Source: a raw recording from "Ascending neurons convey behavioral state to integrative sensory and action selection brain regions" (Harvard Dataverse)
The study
A screen of ascending neurons, which project from the fly's ventral nerve cord to the brain. Their axons were imaged by two-photon microscopy while tethered adult female Drosophila behaved on a ball, spontaneously or after CO2 puffs.

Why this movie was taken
It is one of 50 such videos, one per driver line. Lines label different neurons and are not controls for each other. Top: side camera, fly facing right, scale unknown. Bottom: synchronized cross-section of axons in the neck connective. Cyan is OpGCaMP6f (brighter when calcium rises), red is tdTomato (activity-independent), whitish is both. White outlines and magenta numbers (0, 1, 2) are the authors' axon ROI marks, not fluorescence, and can hide axons. 300 frames at 30 frames/s, 0 to 9.97 s; the two-photon image updates only about 4.3 times/s and is held in between. About 0.17 µm/pixel horizontally. CO2 puff from a needle in front of the fly at 3.1-4.1 s (±0.2 s). Limits: compressed, shrunken, automatically chosen excerpt; one of six camera views; speckle is noise and may mask small changes; black margins are probably padding or motion correction; fastest steps barely resolved.

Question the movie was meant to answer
Does fluorescence in the outlined axons change, and does any change relate to the fly's behavior or the puff?

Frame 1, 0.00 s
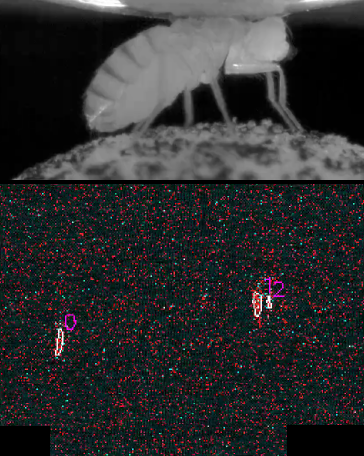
Ascending neurons carry reports from the fly's ventral nerve cord, which drives and senses the legs and abdomen, up to the brain. Their axons pass through the neck connective, where the bottom view cuts across them. Recordings of this kind use an upright cross-section that spans depth (PMC9605690), so the axons pass through the plane rather than lying in it. Axon 0 lies well apart from 1 and 2, so they probably run on opposite sides of the connective. When such an axon fires, calcium enters through voltage-gated channels and OpGCaMP6f brightens, typically within about a hundred milliseconds and fading over several hundred more. tdTomato ignores activity, so it marks the axons when they are silent and exposes movement of the tissue.

The experiment asks whether these axons follow what the body does or respond to the CO2 puff. Flies detect CO2 with antennal neurons, and the air flow itself can also stimulate the antennae. Any effect on ascending axons could therefore come indirectly, through descending commands and the movements they evoke.

For now the axons appear to be near a low-calcium baseline: tdTomato fills axons 0 and 1, while OpGCaMP6f specks around all three are sparse, only somewhat denser than in the tissue between them, as resting sensor would be. The outline largely hides axon 2. The fly has its visible legs planted on the ball, forelegs reaching forward and abdomen curved down, a posture consistent with standing, though one frame cannot prove stillness.

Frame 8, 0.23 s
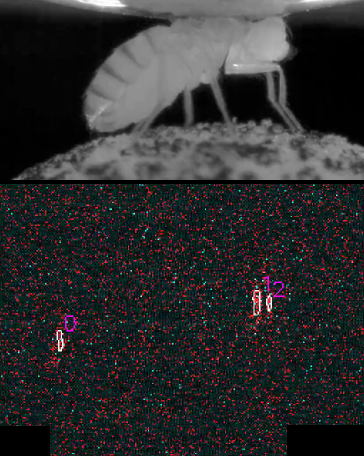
The fly is standing still and its ascending axons stay quiet. Over this quarter second the legs keep their footing, the abdomen holds its curve and the ball's surface pattern does not turn, which strengthens the earlier reading of a standing posture. Standing still is not neural silence: leg motor neurons probably keep some muscles under tension, and leg proprioceptors probably keep signalling load and joint angle within the nerve cord. Little of that, if any, appears to reach these axons as a calcium rise.

The one new axon image again shows tdTomato in axon 1, and now also within the outline of axon 2, so axon 2 is labelled too. The sparse OpGCaMP6f around the axons is no denser than before, although sparse firing could go undetected. The outlines changed shape slightly, most clearly at axon 0, but they are redrawn for each image, so this does not show that the axons themselves changed.

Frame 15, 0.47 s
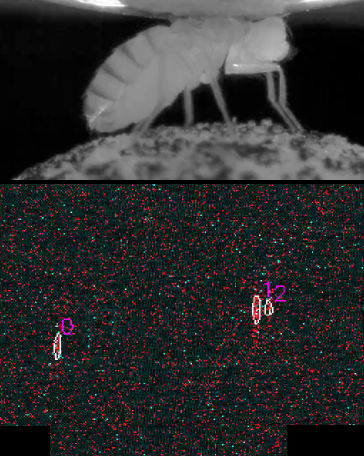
The fly keeps standing and none of its three axons shows a calcium rise, so the quiet baseline now spans almost half a second before the puff. The visible legs hold the same footholds and the ball stays still beneath them. In the new axon image, tdTomato fills axons 0 and 1 and part of axon 2, while the sparse OpGCaMP6f around them stays at its resting level.

All three axons have moved slightly the same way, toward the bottom of the cross-section, and tdTomato moved with their outlines. This suggests that the connective itself shifted. Small movements of the gut, blood or neck muscles could probably do this without any visible leg movement, though residual scan or registration error could look the same. Because OpGCaMP6f did not brighten along with it, the shift is not evidence of firing.

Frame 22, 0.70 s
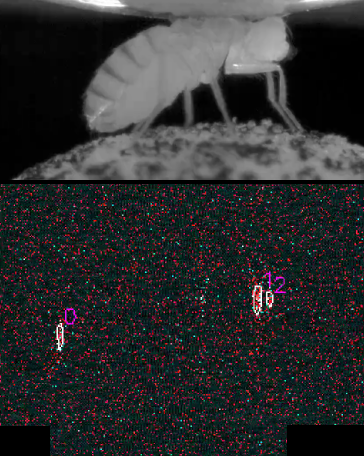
The fly keeps standing and its axons stay near baseline, while the connective appears to swing back. Axons 0, 1 and 2 move together toward the top of the cross-section by a similar amount, reversing the previous displacement, and tdTomato still fills them. A shift shared by axons so far apart fits the tissue moving nearly as one piece. Its reversal fits a brief push and recoil, perhaps from gut, hemolymph or neck muscle movement, better than a steady drift, but scan or registration error remains possible.

OpGCaMP6f does not rise clearly in any outlined axon. Between axon 0 and the other pair, OpGCaMP6f specks, some whitish, form a cluster several times denser than the tissue on either side of it, with extra tdTomato in the same place. Both markers together make a faint unoutlined process likely, though not an active one. The legs keep their footholds and the ball does not turn, so the tissue can apparently shift without stepping, and axon position alone says nothing about walking.

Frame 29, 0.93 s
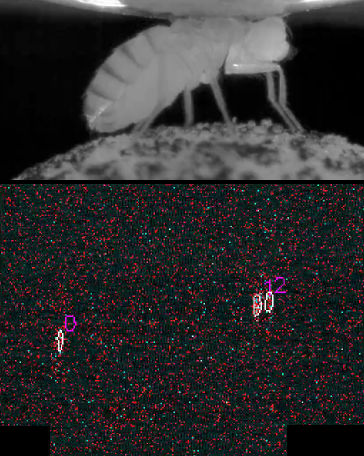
The fly is still standing and none of its three axons shows a convincing calcium rise, so the quiet baseline before the puff now approaches one second. The legs keep their footholds, the abdomen holds its curve and the ball does not turn.

In the one new axon image, all three axons have again shifted slightly toward the bottom of the cross-section. Moving down, up and down again fits a connective that wobbles back and forth better than the single push and recoil I suggested earlier, though registration error is still possible.

Inside axon 1, tdTomato looks weaker, with a few pale specks along its shortened outline. tdTomato does not report activity, and axons running through this plane should stay in it when the tissue slides lengthwise, so few photons and the covering outline explain the dimming best. A few pale specks without a sustained OpGCaMP6f increase are not good evidence of firing. The cluster between axon 0 and the pair has thinned and lost its extra tdTomato, but its OpGCaMP6f specks still outnumber those beside it, so a faint process there remains plausible.

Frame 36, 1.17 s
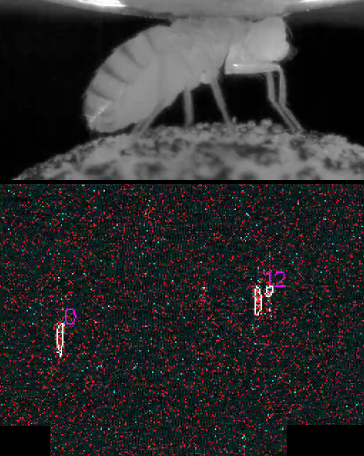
The fly keeps standing with the same footholds and an unmoving ball, and its ascending axons remain near baseline. In the new axon image, tdTomato again fills axon 1 clearly, while OpGCaMP6f does not rise convincingly in any outlined axon. The quick return of tdTomato supports reading its earlier dimming as photon noise and outline cover rather than a lasting change in the axon.

Axon 2's outline has shrunk to a small upper piece, but pale specks just below it suggest that part of the axon now lies outside the outline. The axon itself probably has not shrunk. Axons 1 and 2 lie slightly higher and axon 0 barely moves, so this is only weak support for a shared wobble.

The group between axon 0 and the pair is again clear in both tdTomato and OpGCaMP6f. Recurrence in two markers favours a faint unoutlined process, without showing that it is active.

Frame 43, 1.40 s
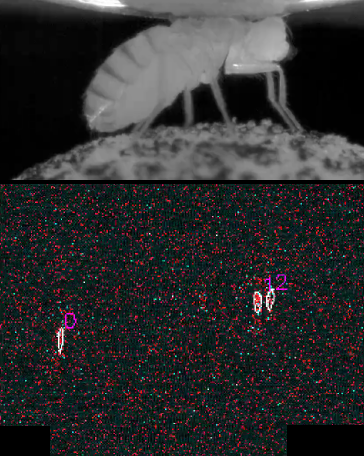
The fly goes on standing and its three ascending axons stay near baseline, so stable posture and low calcium have now coincided for 1.4 s before the puff. Its legs keep the same footholds and the ball does not turn. In the one new axon image, tdTomato still marks axon 1, and no outlined axon shows a clear OpGCaMP6f rise. The few OpGCaMP6f specks just below axon 1 are too sparse to count as firing.

Axon 2's outline is long again and covers the place where specks lay outside it before, which supports the view that the axon had not shrunk. Axon 1's outline is now shorter, yet tdTomato specks continue above and below it, so the outline probably misses part of that axon too. The axons' centres barely move, so the connective shows no clear wobble here.

The small group between axon 0 and the pair recurs in the same place, with both tdTomato and OpGCaMP6f above the tissue beside it and little different from the last image. That favours a faintly labelled, unoutlined process over chance noise, but gives no sign that it is active.

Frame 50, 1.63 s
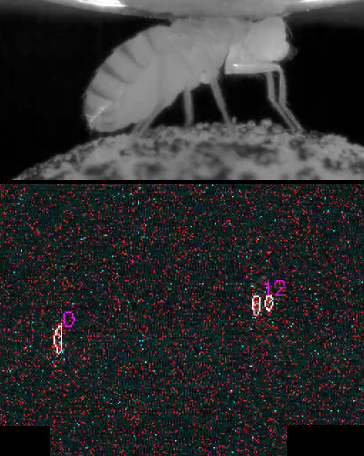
The fly holds its standing posture and its three ascending axons remain near baseline: the legs keep their footholds, the ball does not turn, and OpGCaMP6f does not rise clearly in any outlined axon.

In the one new axon image, tdTomato looks weaker inside axon 1's small outline, but the total around the pair is little changed, so few photons and outline cover probably explain it. The faint group between axon 0 and the pair has gone. It was also missing at 0.47 s, the other time the pair sat low in the cross-section, and present when the pair sat higher. That pattern fits a real thin process or sheet that this small displacement carries out of the section, and is hard to get from chance noise.

Axons 1 and 2 sit slightly lower while axon 0 sits slightly higher. If real, this would be a small tilt or deformation of the connective rather than the one-piece shift I described earlier, but redrawn outlines or registration error could account for it.

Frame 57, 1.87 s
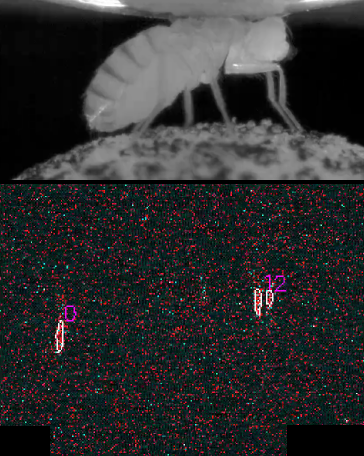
The fly keeps standing and its three ascending axons still show no convincing calcium rise, so low calcium has accompanied stable posture for nearly 1.9 s before the puff. The legs keep their footholds and the ball stays still. In the new axon image, tdTomato is strong again in axons 0 and 1 without a matching OpGCaMP6f increase. The return of tdTomato in axon 1 fits its earlier weakness being photon noise or outline cover rather than a change in the axon.

All three axons have moved slightly toward the top of the cross-section. This shared movement favours the connective shifting nearly as one piece and weakens the tilt I proposed last time, though registration error is still possible.

As the tissue moves back up, the upright streak between axon 0 and the pair reappears in the same place, with OpGCaMP6f and tdTomato both above the tissue beside it. That is what a faint unoutlined process returning to the section would do. Its OpGCaMP6f is no higher than in earlier appearances, so raised calcium need not be involved.

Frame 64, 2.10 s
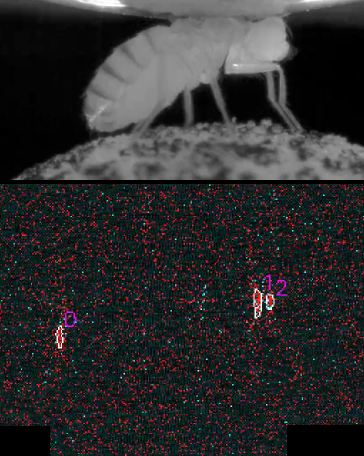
The fly keeps standing and its three outlined axons stay near baseline: the legs hold their footholds, the ball does not turn, and the one new axon image shows no clear OpGCaMP6f rise. Axons 1 and 2 carry strong tdTomato, with axon 2 now filled more clearly than before. Without a matching OpGCaMP6f increase, this probably reflects photon noise or a better-placed outline rather than activity. Axons 0 and 1 have barely moved, so axon 2's slightly lower, shorter outline is more likely redrawing than a shift of the connective.

The upright streak between axon 0 and the pair stays in almost the same place while the tissue stays high, strengthening the case for a faint unoutlined process. OpGCaMP6f specks outnumber those beside it far more than tdTomato does, but this does not prove raised calcium, because a process could simply express more OpGCaMP6f than tdTomato, and autofluorescent tissue could look similar.

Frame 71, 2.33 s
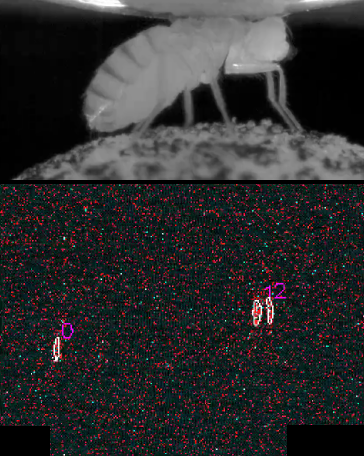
The fly keeps standing and its three outlined axons stay near baseline, but the connective appears to move again. In the one new axon image, axons 0, 1 and 2 all shift clearly and by similar amounts toward the bottom of the cross-section, with axon 0 also slipping slightly outward. Such a shared shift supports nearly one-piece tissue movement, though registration error remains possible. The legs keep their footholds and the ball stays still, so stepping did not cause it, and the puff is not due for about 0.8 s.

tdTomato remains visible in axon 1 but is hard to see inside the outlines of axons 2 and 0. The total around the pair has not fallen, so the outlines probably hide it. OpGCaMP6f does not rise in any of the three.

The upright streak between axon 0 and the pair disappears, as it did at 0.47 and 1.63 s when the pair also sat low. Vanishing for a third time with a downward shift supports a real structure that this movement carries out of the section.

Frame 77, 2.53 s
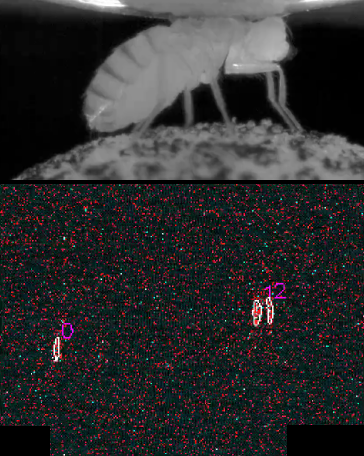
The fly keeps standing through this fifth of a second, with its legs on the same footholds, its abdomen curved as before and the ball still. Its posture was therefore steady up to about half a second before the puff is expected.

The axon image is the same one held from the previous note, so it says nothing new about calcium. The unchanged OpGCaMP6f and tdTomato are not further evidence that the axons stayed silent, nor that the connective came to rest after its shift.

The body view does add one point. No step or visible postural change followed that shift within 0.2 s, so it was probably not the start of a leg movement. Internal motion of the gut, hemolymph or neck muscles, or registration error, remains a better explanation.

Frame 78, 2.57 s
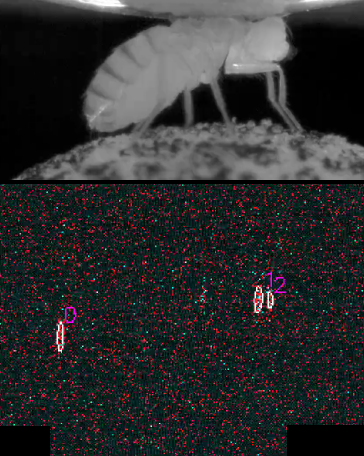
The connective appears to swing back while the fly stands still. Axons 0, 1 and 2 all move by similar amounts toward the top of the cross-section, and axon 0 also moves back inward, reversing the previous shift. This return favours a brief displacement and recoil over steady drift, though registration error remains possible. The change built up over the roughly quarter second between axon images, not within one video frame. The legs and ball stay still, so stepping did not cause it.

tdTomato shows again inside axon 0's outline and stays clear in axon 1. A few OpGCaMP6f specks lie within axon 1, but they are too sparse to show a calcium rise before the puff.

The upright streak of OpGCaMP6f and paler specks between axon 0 and the pair is back too. Its return as the tissue swings back is what a real structure that had left the section should do, without showing that it is active.

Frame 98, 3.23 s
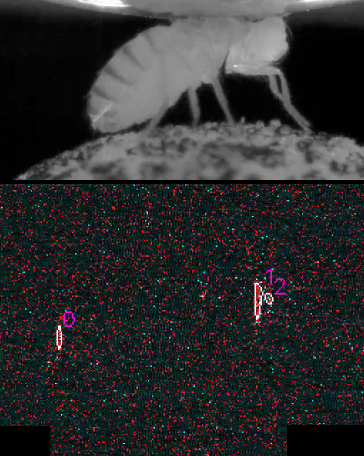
The fly breaks its standing posture and begins to push the ball forward, just as the CO2 puff is due. From about 3.17 to 3.23 s, the visible feet and the ball's surface move together toward the head, so the planted legs are carrying the ball rather than stepping. On a freely turning ball, that is the stroke of backing up. The abdomen tip also draws forward. The timing suggests recoil from CO2 or air flow, detected by the antennae and relayed through descending commands, but puff timing is uncertain by 0.2 s and one episode cannot rule out spontaneous movement.

Two new axon images arrived, and neither shows a clear OpGCaMP6f rise in the outlined axons. tdTomato fills axon 1, now outlined longer, probably from redrawing. The latest image was already on display before the legs moved, so it cannot test whether the axons respond to this movement.

The streak between axon 0 and the pair looks patchier but still stands above the tissue beside it in both markers, so the faint unoutlined process is probably still in the section.

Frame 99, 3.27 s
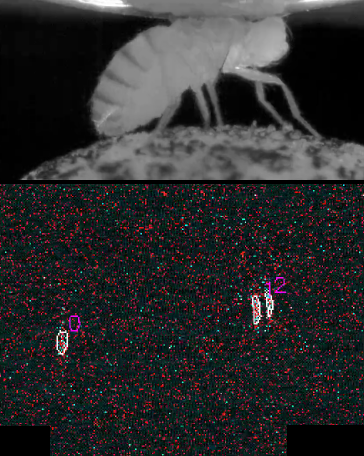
The fly has gone from pushing to backward stepping. In this thirtieth of a second, the hindleg, one middle leg and one foreleg stay planted and move forward with the ball, while the other visible middle leg and foreleg shift rearward against it, as swinging legs do in backing up. The nerve cord's leg circuits are therefore probably alternating stance and swing, which supports the earlier reading of a retreat and, given the timing, perhaps one evoked by the puff.

The one new axon image was collected around movement onset and may contain the first hint of a response. A few OpGCaMP6f and whitish specks gather just above axon 0 and around axons 1 and 2, more than in the last image. They are too sparse to call a calcium rise, so the next image must test it. All three axons also shift toward the bottom of the cross-section, possibly because moving muscles tug the connective, although similar shifts occurred during standing.

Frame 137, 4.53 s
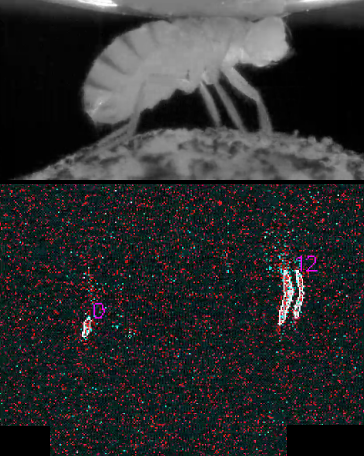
The fly backs away for about a second, then turns to forward walking, and its ascending axons show a probable calcium rise. The ball's surface keeps creeping toward the head until about 4.23 s, a retreat of roughly 0.4 body length spanning most of the puff, with a foreleg lifted off the ball near 3.93-4.00 and 4.10 s. From about 4.27 s the ball mostly turns the other way, and by 4.53 s the hindlegs stretch rearward while the abdomen lifts, so the nerve cord's leg circuits have reversed.

OpGCaMP6f specks around axons 1 and 2 increase slightly by 3.50 s and reach about twice the standing level by 3.73 s, with a similar proportional rise around axon 0. tdTomato around the same axons does not increase, so smear or tissue entering the section is a poor explanation for the whole rise. Because puff and retreat nearly coincide, either could drive it.

All three axons jump toward the top of the cross-section at 3.73 s, much farther than during standing, and sit about 5 µm sideways by 4.53 s, probably because body movement pulls the connective. OpGCaMP6f specks also gather beside axon 0, facing the pair, and above the pair, facing axon 0, without added tdTomato: perhaps unoutlined processes.

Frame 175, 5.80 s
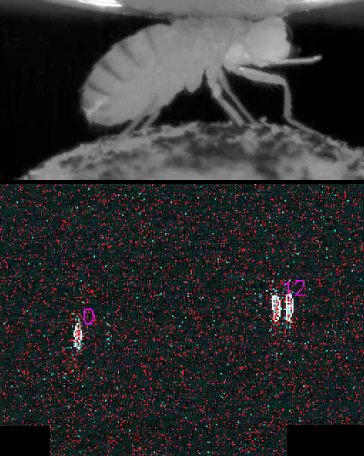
The fly walks forward in bursts for more than a second after the expected end of the puff, and its ascending axons keep a raised but uneven calcium signal. The ball runs toward the tail, fastest near 4.60-4.90, 5.07-5.23 and 5.53-5.67 s, with near-stops between, carrying the fly roughly 1.6 body lengths. A hindleg kicks up behind the abdomen at 4.73 s. A foreleg repeatedly extends in front of the head; much of this accompanies stepping, but near 5.70-5.77 s it stays extended while the ball slows, so some of it is reaching. I see no rubbing that would identify grooming.

OpGCaMP6f around axons 1 and 2 stays above the standing level, peaking again near 5.37-5.60 s at over twice that level; axon 0 fluctuates more. tdTomato around them is unchanged, so a calcium rise remains the better reading. A signal still high after the puff favours a link to movement, but does not prove it.

The axons plunge together at 4.67 s, then partly return, so the long outlines at 4.53 s were probably smeared by motion during scanning. OpGCaMP6f specks beside axon 0, facing the pair, recur at nearly constant spacing as it moves, favouring a real unoutlined process there.

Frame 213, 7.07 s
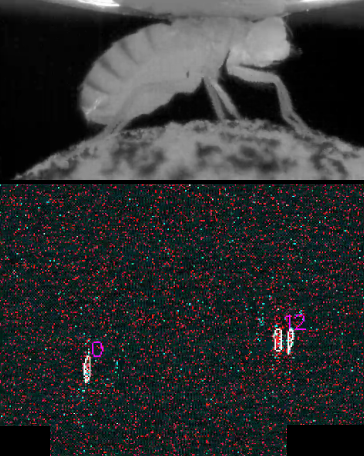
The fly keeps walking forward, with short pauses and brief reversals, about two to three seconds after the expected end of the puff, while calcium in its ascending axons diverges. The ball carries it roughly 1.2 body lengths forward. A foreleg is held out during much of this, often while the ball moves: both are down at 6.24 s, one extends at 6.30 s and again from about 6.37 to 6.63 s, both are down from 6.70 to 6.77 s, one extends again by 6.80 s, and both are down by 7.07 s. Nerve cord circuits are therefore combining locomotion with high foreleg swings or reaches.

OpGCaMP6f around axons 1 and 2 falls close to its standing level in most images, whereas around axon 0 it stays, on average, nearly twice its standing level. The pair's calcium has therefore mostly decayed despite continued walking, which argues against a simple report of stepping. Single images are noisy.

By 6.24 s axon 0 has dropped about twice as far as axons 1 and 2, so the connective can tilt or deform, contrary to my one-piece reading, unless scan timing distorted it. The OpGCaMP6f specks beside axon 0 keep their spacing again, strengthening the case for an unoutlined process.

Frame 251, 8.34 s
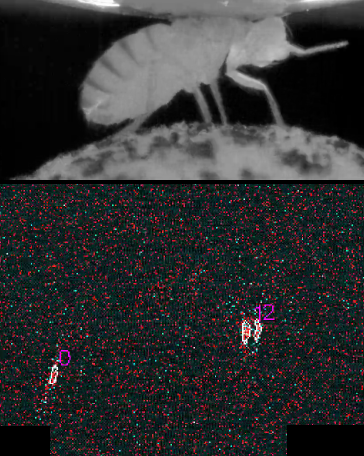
The fly pauses, sprints forward and then briefly backs up, three to four seconds after the expected end of the puff, and its axons carry a moderate OpGCaMP6f rise. From about 7.10 to 7.43 s a foreleg is held out while the ball hardly turns, a reach rather than a step. The fly then covers about 1.3 body lengths forward by 8.13 s, a foreleg rising before the head at 7.70 s and both down at 7.90 s. Near 8.20-8.27 s the ball jerks toward the head by about a quarter body length, then stops as a foreleg is held out at 8.30-8.34 s.

Around axon 0, OpGCaMP6f averages about twice its standing level, and around axons 1 and 2 somewhat above theirs. tdTomato around the axons shows no matching rise, so although short slanted tails at 7.27 and 8.34 s suggest smear by movement during scanning, smear does not account for the extra OpGCaMP6f. It follows no single reach or step.

From 8.14 to 8.34 s, axon 0 again drops much farther than the pair, supporting tilt or deformation of the connective, though scan distortion remains possible. The specks beside axon 0 keep their spacing, as a real process would.

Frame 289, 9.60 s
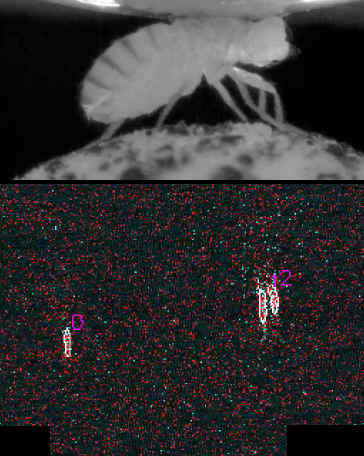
The fly switches back and forth between walking forward and backing up, more than five seconds after movement began, so its nerve cord motor circuits stay engaged long after the puff. It runs forward mainly near 8.50-8.60 and 8.73-8.90 s, eases backward until about 9.17 s, steps forward again, and from 9.43 s pushes the ball toward the head in a second clear retreat that no recorded puff can explain. Both forelegs are down while a middle leg swings at 8.54 s. A foreleg reaches forward at 8.97 s, folds near the head at 9.17 s, extends again at 9.40 s and is down by 9.60 s. Without visible contact or rubbing, I cannot call this head grooming.

OpGCaMP6f specks above and below axons 1 and 2 climb again to about twice the standing level by 9.60 s while tdTomato around them does not, so a calcium rise is the best reading. Axon 0 instead falls toward its baseline, so the axons do not simply rise together. No burst matches either reach.

From 8.77 to 9.17 s all three axons surge together toward the top of the cross-section, then partly return, probably as body movement pulls the connective. Axon 0 falls farther than the pair by 9.60 s, again suggesting deformation.

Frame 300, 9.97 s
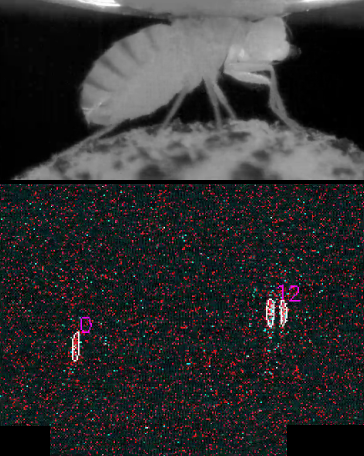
The fly finishes its second retreat, makes one more quick reach and then nearly stops. The ball still turns toward the head until 9.67 s, when both forelegs shoot forward off it together; they are back on it by 9.70 s, so the nerve cord can drive the pair in synchrony. The middle legs change footholds by 9.80 s, then the feet and ball barely move to the end. This pause is too short to call a return to standing.

The single new axon image was probably collected during or just after the reach, so it cannot show whether calcium falls with the pause. OpGCaMP6f stays at nearly twice the standing level around axons 1 and 2, with unchanged tdTomato, while axon 0 is back at baseline. All three axons shift sideways by similar amounts, while the pair drops farther than axon 0, again suggesting partly shared movement with deformation.

Across the excerpt, OpGCaMP6f rises once the fly moves and tdTomato does not, which points to calcium rather than tissue motion. The rise is modest and uneven, peaks differently in axon 0 and the pair, and is not locked to any step, reach or walking direction. It outlasts the puff, so it fits prolonged activity somewhat better, but puff and movement began together and that link remains unproven.

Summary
Ascending neurons carry signals from the fly's nerve cord, which senses and drives the body, through the neck connective to the brain. OpGCaMP6f reports calcium in their axons; tdTomato marks the axons whether or not they are active. From 0 to about 3.17 s the fly stood on fixed footholds while the three outlined axons showed only resting OpGCaMP6f, although the connective wobbled slightly. At 3.17 s, around puff onset, planted legs pushed the ball toward the head, and the fly backed up by about 0.4 body length until about 4.23 s. It then reversed and walked forward in bursts, with high foreleg swings and reaches, short pauses and brief backward pushes; a second clear retreat ran from about 9.43 to 9.67 s, and feet and ball were nearly still from 9.80 s. OpGCaMP6f around axons 1 and 2 doubled by 3.73 s, fell close to baseline by about 6-7 s and rose again by 9 s; axon 0 rose by a similar proportion, stayed up longer and ended at baseline. tdTomato did not rise. The first retreat may have been evoked by CO2 or air flow, but one episode cannot show this.

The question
The movie answers it partly. Fluorescence does change: OpGCaMP6f around the outlined axons is low throughout standing (0.00, 1.17 and 2.33 s) and averages more than one and a half times that level afterwards, reaching about twice it around axons 1 and 2 at 3.73, 5.37 and 9.57 s. tdTomato in the same places stays level, which makes defocus or smear a poor explanation. The rise continues long after the puff should have ended and returns during later movement, so prolonged activity fits somewhat better than a direct puff response. However, puff and movement began almost together, and once the fly was moving the signal followed no individual step, reach or walking direction. The final pause is too short, with too few axon images, to test whether calcium falls at rest.

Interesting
1. The connective moves with the body. All three axons sit about 5 µm sideways from their starting place at 4.53 s, and 2.5–3 µm away at 9.97 s. Posture or muscle tension may pull the connective; unequal drops of axon 0 and the pair suggest deformation. I am fairly sure of the displacement, less of its cause. Faster volumetric imaging of tdTomato with neck and abdomen tracking could test it.

2. Faint unoutlined structures appear and vanish. During standing, a streak between axon 0 and the pair shows both markers and disappears whenever the tissue shifts downward. During movement, OpGCaMP6f specks appear beside axon 0, facing the pair, and above the pair, facing axon 0, without added tdTomato. I am fairly sure all three are real, unsure whether the last two are active processes or autofluorescent tissue moved into view. Averaging registered raw images and labelling the line anatomically would help.

3. Axon 0 and the pair peak at different times: the pair falls while the fly walks forward at 6-7 s, when axon 0 stays raised, and the reverse holds by 9.6 s. Left and right axons might report different things, such as turning, or photon noise could exaggerate the difference; my confidence is low. Ball rotation on all axes and longer recordings, with CO2, plain-air and no-puff trials, could separate these.

